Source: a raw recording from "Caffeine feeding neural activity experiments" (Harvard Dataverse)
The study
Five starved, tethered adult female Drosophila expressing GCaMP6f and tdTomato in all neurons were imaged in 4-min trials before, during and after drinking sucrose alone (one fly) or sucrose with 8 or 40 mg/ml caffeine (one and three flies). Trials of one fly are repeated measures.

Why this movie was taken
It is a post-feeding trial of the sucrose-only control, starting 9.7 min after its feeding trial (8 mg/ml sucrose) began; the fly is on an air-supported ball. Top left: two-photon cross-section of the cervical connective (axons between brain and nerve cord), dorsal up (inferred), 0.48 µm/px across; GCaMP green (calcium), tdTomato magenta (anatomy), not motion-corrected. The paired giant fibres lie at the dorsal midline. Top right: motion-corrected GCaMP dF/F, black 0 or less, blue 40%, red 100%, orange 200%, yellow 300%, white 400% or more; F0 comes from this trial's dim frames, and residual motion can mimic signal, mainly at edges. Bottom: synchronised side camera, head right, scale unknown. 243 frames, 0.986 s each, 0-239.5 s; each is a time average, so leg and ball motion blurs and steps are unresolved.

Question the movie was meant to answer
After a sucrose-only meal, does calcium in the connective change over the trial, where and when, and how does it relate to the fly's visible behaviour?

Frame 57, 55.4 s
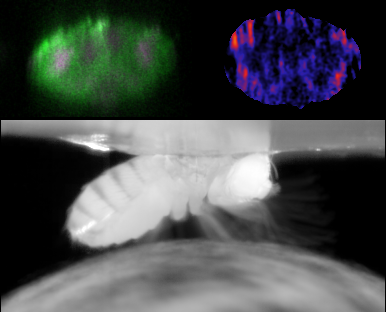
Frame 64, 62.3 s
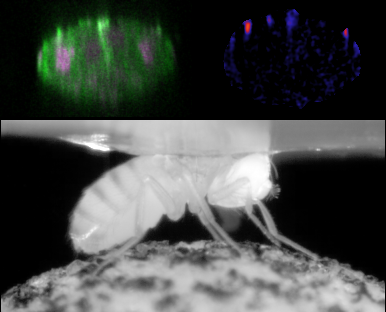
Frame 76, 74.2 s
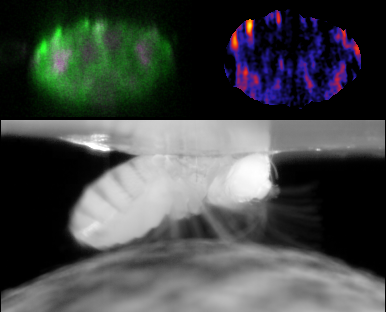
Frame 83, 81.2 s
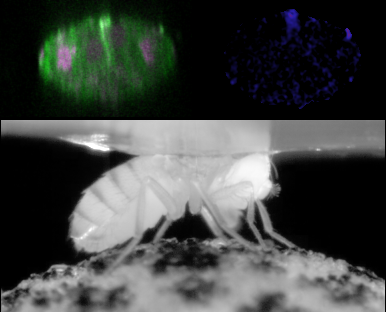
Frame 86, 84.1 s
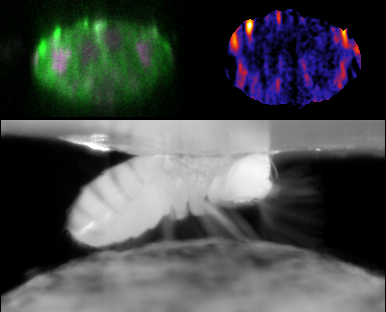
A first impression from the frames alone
Two dorsal axon strands often trade places within a walking bout. Seen: the strands often swap within one or two seconds while the fly keeps walking. The narrow dorsal strand is strong at 54.4 s and the inner dorsolateral strand takes over at 55.4 s. The inner strand dominates at 74.2 s and the dorsal strand at 75.2 s; the dorsal strand dominates at 127.7 s and the inner strand at 129.6 s. The inner strand is high with the dorsal strand weak or nearly off at 177.2 and 211.8 s, and the order reverses between 191.0 and 197.9 s. Counterexamples: both are high at 38.6 and 143.5 s, so the relation is a tendency. The notes call the dorsal strand unexplained flicker; partial reciprocity could explain some of it. Inference: the axons may carry alternating components of walking, such as turn versus forward drive, or different leg coordination. Rolling of the connective could also raise one edge signal and lower the other.

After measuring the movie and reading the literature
Two walking-active axon strands: swaps at chance rate
In one walking fly, two bright strands of nerve fibres in the neck do swap rank from second to second, but no more often than two unrelated signals would, so this recording gives no good evidence that one switches off as the other switches on.

Two tests that the turning interpretation needs could not be run: signed ball velocity is not recoverable from the averaged side view, and the 16 Hz stack was not available. The test that could be run, for swapping above chance, came out against the claim.

The reader saw two axon strands on one flank, one near the dorsal midline and one inner dorsolateral, exchange dominance during walking. Most named frames hold up: 182/107% at frame 130 and 67/179% at 132; 72/176% at 194 and 136/59% at 201. One does not: between frames 56 and 57 both strands fall.

Over all frames both strands rise with walking and correlate positively (r=0.55). Within 139 walking frames r=0.08, and large swaps occur in 10 of 110 consecutive pairs against 10.6 expected. Changes are opposite in 61 of 110 pairs. In the same fly before feeding r=+0.24, with 3 of 48 swaps against 3.2 expected and 20 of 48 opposite changes. Injected anticorrelation of -0.33 would have been detected 100% and 87% of the time in the two trials; -0.20 only 80% and 52%, so a weak effect could be missed.

One measurement leans the other way: after removing blur, mean and motion, r is -0.17 in this trial (interval -0.37 to 0.01, one-sided p=0.04, one of many tests), but +0.02 before feeding.

What remains is modest. In this trial the two strands are less coupled to each other than either is to the outer strand (differences 0.37 and 0.28, both intervals above zero); before feeding the differences are similar but their intervals reach zero. The fluctuations are not pixel noise. Distinct partner regions are not established for the inner strand.

Could processing make this? Averaging over about 1 s hides faster alternation, and stills invite selection of striking frames. Residual motion is not excluded: the tdTomato difference between strands follows the green difference (0.71, 0.60). It is not the opposite-edge pattern that rolling predicts, because tdTomato varies together at the two sites and less than green.

The source paper reports walking-associated fluctuations; the passages read compare no strands within walking. The nearest paper opened, PMC9605690, already shows at this site that walk-related descending axons differ within walking, largely with turning. Two unidentified strands in one fly add little. Cell identity, direction of the axons and cause are untested.

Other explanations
1. Weak true reciprocity (turn versus forward drive, leg coordination), about 0.08. For: motion partial -0.17, p=0.04, this trial; power for r=-0.2 is only 80% here and 52% pre-feeding. Against: chance swaps, no negative raw r in either trial, not repeated. The test it needs, signed ball yaw and forward velocity, cannot be run: the averaged side view gives no sign. Exploratory, uncorrected: I-D against fore-leg brightness -0.25 and -0.47, the same sign in both trials; against abdomen +0.08 and -0.43; blur +0.13 and -0.31; streak angles |r| 0.16 or less. So a leg-linked difference between strands is not excluded.

2. Rolling or residual motion, about 0.12 as main cause. For: several-pixel shifts in walking; the I-D green difference follows the I-D tdTomato difference (0.71, 0.60), and I dF/F follows its own tdTomato (0.76, 0.75). Against: tdTomato at D and I varies together (0.36, 0.67), not oppositely; its variation is 7-13% against 22-27% for green; removing own-site tdTomato leaves D-I +0.25, +0.23; shift, blur and mean explain 17% of D and 33% of I here, 43% and 36% pre-feeding. Green bleed-through into the tdTomato channel is my inference and was not tested.

3. Selective reading of still frames: included in the best explanation.

4. Pixel noise or display saturation: rejected.

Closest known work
Nearest: PMC9605690 (opened in part). Same: walking-related axons imaged at the same site differ in activity within walking, largely with turning. Differs: descending-only label, signed ball velocity, several flies. Left as new here: only that two unidentified strands in one pan-neuronal fly are weakly coupled, which is not a new principle.

PMC6197219 (opened in part): left and right DNa01 partly correlated (0.53), differing with turning; an identified pair.

PMC10076225 (opened in part): ascending neurons encode walking or narrower features such as turning; sparse lines.

PMC12778575 (opened in part): DNa02 and DNg13 have largely non-overlapping inputs, so can be recruited independently; identified cells, patch clamp.

PMC9411199 (opened in part): data source.

PMC12279373 (abstract only): specialised steering cells.

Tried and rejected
Negative D-I relation by raw, blur-partial, differenced, lagged (-4 to +4) and bout-interior tests: none reliably negative; only the motion partial in this trial reaches p=0.04 uncorrected. Bout-interior r ranges -0.12 to +0.30 by threshold. Own registration of the raw panel: green D-I +0.14 and +0.38. Swaps above chance: none at 12 settings in either trial. Distinct partner maps: withdrawn for I. Positive control: D against the adjacent midline region is -0.32 here, but -0.02 pre-feeding and possibly a motion effect, so injected signals are the better power test. Not run: signed yaw, 16 Hz stack, other trials of this fly.

